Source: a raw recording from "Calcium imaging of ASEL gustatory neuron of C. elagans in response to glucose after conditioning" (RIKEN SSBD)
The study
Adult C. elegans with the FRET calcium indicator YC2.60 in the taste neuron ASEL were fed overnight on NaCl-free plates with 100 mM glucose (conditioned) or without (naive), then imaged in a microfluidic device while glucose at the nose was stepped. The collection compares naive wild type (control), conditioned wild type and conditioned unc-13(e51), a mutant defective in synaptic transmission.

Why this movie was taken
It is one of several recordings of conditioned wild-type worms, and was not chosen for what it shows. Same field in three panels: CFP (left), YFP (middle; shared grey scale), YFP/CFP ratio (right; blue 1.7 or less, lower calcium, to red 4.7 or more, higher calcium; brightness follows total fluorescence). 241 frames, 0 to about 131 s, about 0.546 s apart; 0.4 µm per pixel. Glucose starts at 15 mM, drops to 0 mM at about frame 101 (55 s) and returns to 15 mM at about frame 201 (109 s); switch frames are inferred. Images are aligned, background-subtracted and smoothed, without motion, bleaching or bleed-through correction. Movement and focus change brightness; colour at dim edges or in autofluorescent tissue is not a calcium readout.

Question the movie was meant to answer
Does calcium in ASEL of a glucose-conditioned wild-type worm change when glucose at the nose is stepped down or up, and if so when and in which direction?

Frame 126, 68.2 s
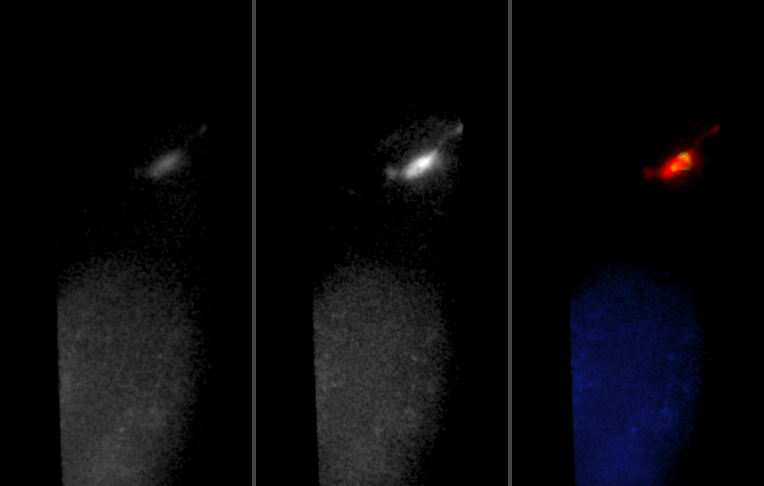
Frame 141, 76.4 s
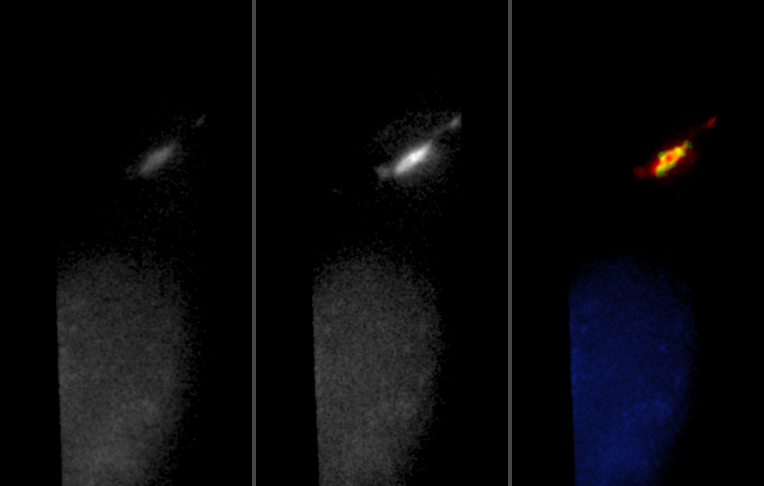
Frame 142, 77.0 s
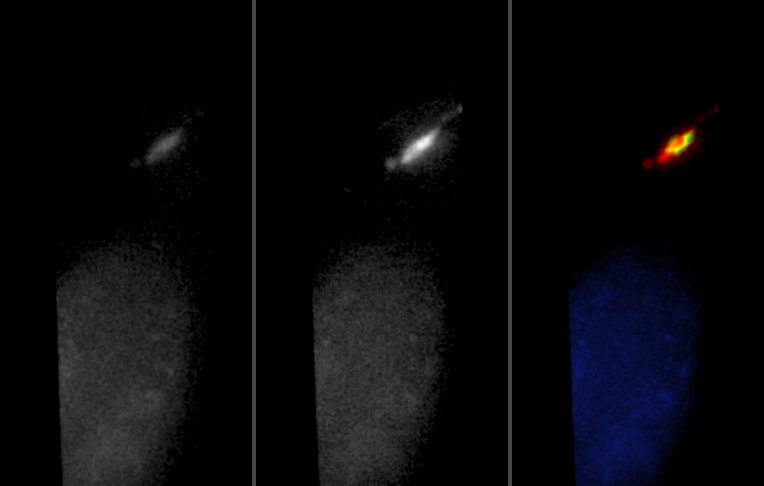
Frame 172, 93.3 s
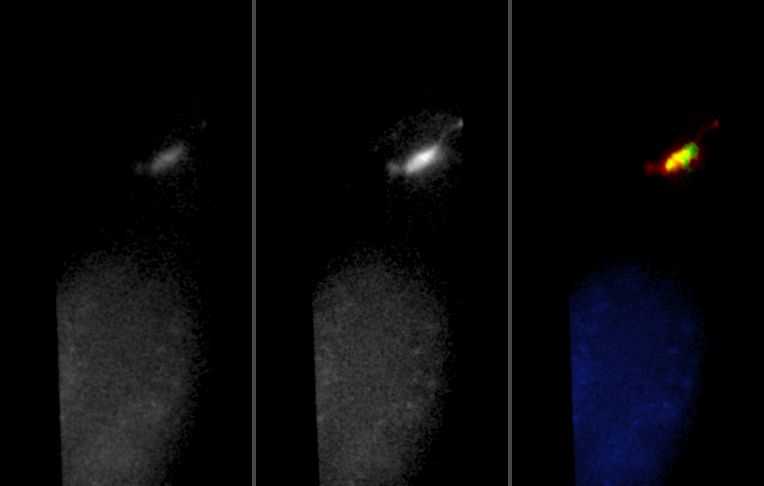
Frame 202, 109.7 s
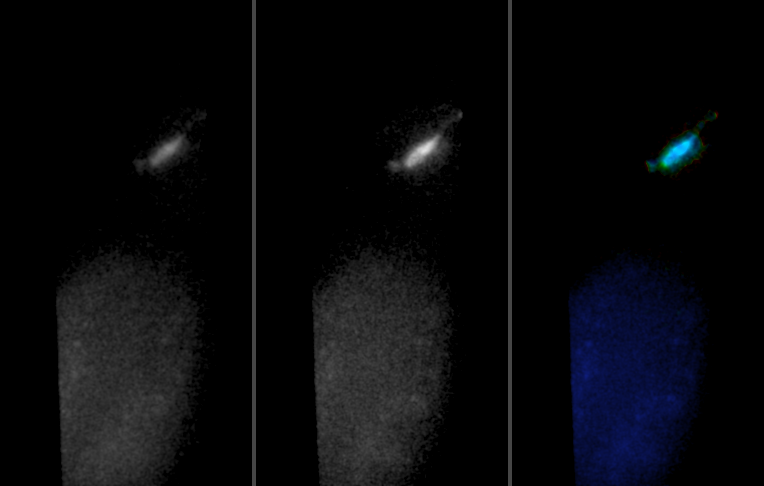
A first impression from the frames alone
High-calcium state starts about 11 s late and ends about 14 s early, so a single fluid delay cannot explain it. The frames show ASEL entering its highest state only by about 67 s (ratio near 4.6) and leaving it from about 94.5 s. The inferred glucose-free window is 55 to 109 s. A fixed delivery lag would move onset and offset in the same direction, but here the window is shortened at both ends. Established knowledge: the earlier notes report that three other conditioned worms and one naive worm jump within about a second of the switch and stay high until about the return. Inference: the high state may be an internally timed plateau that glucose removal permits or favours but does not clock. Two separate delivery faults remain possible.

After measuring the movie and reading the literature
Taste neuron's calcium rise misfits the glucose step
In one of four glucose-fed worms examined, calcium in the left salt-taste neuron rose in two steps, the first starting before glucose was due to be removed, and fell about 14 seconds before it was due back; no test could tell whether the neuron or the fluid delivery was irregular.

The tests that would name the cause cannot be run: there is no dye or valve record at this nose and only one pulse length. The claim is therefore about timing, in 1 of 4 conditioned wild-type recordings (1 of 5 wild type).

ASEL normally treats glucose removal as activating. The likely source paper says its calcium stays high while glucose is low and drops quickly on return (PMC10503759). This worm departs from that, but was half described. The YFP/CFP ratio begins to rise at frame 93, climbs from frame 98 and reaches 3.8 at frame 102; the inferred switch is frame 101. It sags to 3.1 and only at frames 122-124 jumps to 4.66. From frame 174, 27 frames before the inferred return, it decays to about 2.25. The top state is late and its end early, yet the first response is early. The channels move oppositely, the tissue ratio is nearly flat and speed does not predict ratio change overall. Against a clean reading, two of the steps coincide with head shifts.

The pattern repeats in 0 of 5 other movies. All five start at about frame 102, and the four wild types hold until about 201. The inferred clock fits them, and a single constant lag cannot explain this worm.

What remains is the neuron or the plumbing. For the plumbing: the terminal fall looks like a glucose-return fall, and no clear response follows at frame 201. A new test weakened the first point: smaller spontaneous falls at constant glucose, in this worm and in conditioned 6, have the same time constant, about 5 s. For the neuron: 4 of 4 conditioned worms fluctuate at constant glucose, and the single unc-13 worm, on time at onset, showed four transients rather than a plateau. That worm moved far around its first two transients, and no spontaneous fall seen was as large as the one to be explained. ASEL can depolarise in an all-or-none way to salt, but that response lasted as long as the stimulus, and carrying it over to glucose is inference.

I favour irregular intrinsic activity (about 50%) over unstable delivery (about 40%), a near tie. A plateau with its own 30 s timer has almost no support. The passages read give averages and per-worm summaries; figures and the raw-data table were not seen. Spatial smoothing and display scaling cannot create these time steps. A tracer dye with pulses of several lengths, and the single traces of all 13 conditioned worms, would decide.

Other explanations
1) Unstable delivery at this nose (about 40%). FOR: the full-size fall overlays real glucose-return falls (tau 3.5, 5.2, 3.5 s in conditioned 6, 9, 8), and no clear response follows at f201, as expected if glucose had already returned; a moving boundary could give early step, sag and late step; head shifts accompany f93 and f122. AGAINST: needs several faults while 5 of 5 companions are on time; fall speed is not specific. No dye or valve record.
2) Single fixed lag (<2%): excluded on the inferred clock, because edges shift early, late and early.
3) Motion, focus, bleaching, autofluorescence (about 3%): reciprocal channels, flat tissue ratio, motion correlation 0.05.
4) Internally timed plateau near 30 s (about 5%): 0 of 4 other wild types end early; one pulse length only; untestable here.

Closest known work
Nearest: PMC10503759 (opened, passages): same assay and neuron; on average a sustained rise on glucose removal, rapid drop on return, higher mean after conditioning, response kept in unc-13. Left as new: one worm's mistimed, two-step, early-ending response, cause unknown.
PMC6401061 (opened, passages): ASEL shows regenerative all-or-none depolarisation to NaCl, with concentration changing its probability; it lasted through the puff. Differs in stimulus and method, and speaks against spontaneous ending.
PMC8429449 (opened, passages): ASEL desensitisation and transient NaCl calcium responses; different stimulus.
PMC6894930 (abstract in search only): response reliability in AIA, another cell.

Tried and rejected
The first unc-13_2 trace lost the neuron when it moved about 160 px; ratios above 6 were a tracking error and its numbers in a check are void; retracked in checks. A check's 'fraction of step' for unc-13 is meaningless (plateau equals baseline). Fall kinetics as a test of intrinsic ending versus glucose return: tried and not discriminating; several fits hit the 40 s bound and are not used. Motion as the sole cause: rejected, but two steps do coincide with shifts. Processing: frames are aligned, background-subtracted and smoothed (0.9 px, 2.5 px for ratio) and display-scaled; spatial smoothing cannot make steps in time, no frames were skipped or duplicated, and my ratio comes from the grey panels. 8-bit gamma panels limit absolute ratios, not timing. No projection or averaging over worms was involved. naiveWT_14 and UNC13_5 were not opened (limit of five).

